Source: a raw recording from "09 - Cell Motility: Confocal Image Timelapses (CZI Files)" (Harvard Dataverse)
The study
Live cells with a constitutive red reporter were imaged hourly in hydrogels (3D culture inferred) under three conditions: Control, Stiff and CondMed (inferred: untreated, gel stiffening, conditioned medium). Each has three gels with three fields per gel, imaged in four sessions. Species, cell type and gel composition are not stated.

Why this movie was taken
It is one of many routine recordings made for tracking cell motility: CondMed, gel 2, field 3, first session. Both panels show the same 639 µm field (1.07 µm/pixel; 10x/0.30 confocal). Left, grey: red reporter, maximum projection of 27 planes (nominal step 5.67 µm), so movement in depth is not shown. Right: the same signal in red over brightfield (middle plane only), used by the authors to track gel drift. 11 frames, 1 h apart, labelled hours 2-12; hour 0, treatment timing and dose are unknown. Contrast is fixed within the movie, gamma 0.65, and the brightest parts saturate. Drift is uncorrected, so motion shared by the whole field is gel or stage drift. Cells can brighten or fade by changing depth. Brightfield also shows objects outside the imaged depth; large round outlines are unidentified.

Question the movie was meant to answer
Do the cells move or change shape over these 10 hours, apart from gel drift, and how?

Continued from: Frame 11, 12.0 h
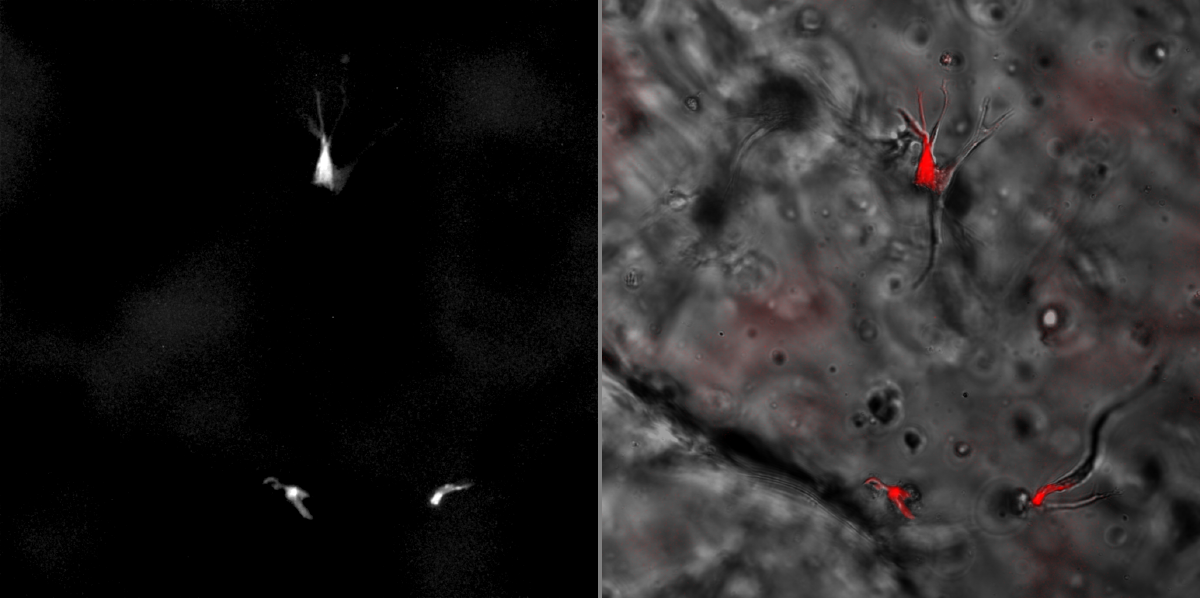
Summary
Three reporter-positive cells or groups reshaped within the gel while their bodies stayed in place. Cells in 3D gels generally balance actin-driven protrusion against adhesion, contraction and matrix resistance; this balance probably operates here, though none of these components was imaged. The compact cell changed most. From 3 h its anchored arm flared, shrank, briefly grew a prong (8 h) and formed a loop along a rounded clear outline (9-11 h), probably as cytoplasm moved along the neck. At 11 h a second protrusion appeared on another side of the body, and by 12 h it had lengthened as the first arm's knob emptied.

The branched cell kept its main arms but remodelled smaller ones. Its lower side branch withdrew from 4 h and collapsed to thin threads at 6 h. An upper-right prong retracted about 30 µm at 9 h and regrew along the same path at 11 h. One upper-fork prong shortened until 8 h and lengthened again from 10 h. The long-armed cell kept its brightfield outline while reporter gathered at its base, mainly before 9 h.

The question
The cells changed shape but did not clearly migrate. The gel drifted about 7-10 µm; relative to it, the reporter centres shifted under 5 µm through 10 h, and the compact cell's 6 µm at 12 h comes largely from its new arm. Compare 5, 7 and 10 h for the compact cell's first arm, 11-12 h for its new one, and 8, 9 and 11 h for the branched cell's lost and regrown prong. Faint arm signals need care, because haze rises and falls with the same time course in control gels. The movie answers the question partly: large lateral travel is excluded for these cells, but movement in depth is not. Cells in two control fields also mostly reshaped in place, and so few cells reveal nothing about the effect of conditioned medium.

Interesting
1. The compact cell's second arm grew as its first emptied, suggesting competition for cytoplasm or actin before repolarisation. Confidence: moderate for the new arm, low for competition. Test: image F-actin every few minutes in 3D, inhibiting Arp2/3 or myosin II separately, and follow whether the body moves later.

2. The long-armed cell's brightfield process extends far beyond its reporter. It could be a very thin arm or an empty channel left by earlier migration; if empty, its fixed position would not demonstrate adhesion. The branched cell's prong, regrowing where a faint thread remained, raises the same possibility of reused paths. Confidence: low. Test: membrane dye with a labelled gel, and earlier recording.

3. The branched cell's lower stem lost its reporter and its lower side branch collapsed, while one upper-fork prong regained length and gained reporter as its upper-left neighbour lost it. This could be slow redistribution between arms. Confidence: moderate for the branch changes, low for polarisation. Test: reporter volume measured in drift-corrected stacks over several days, with embedded beads reporting traction.

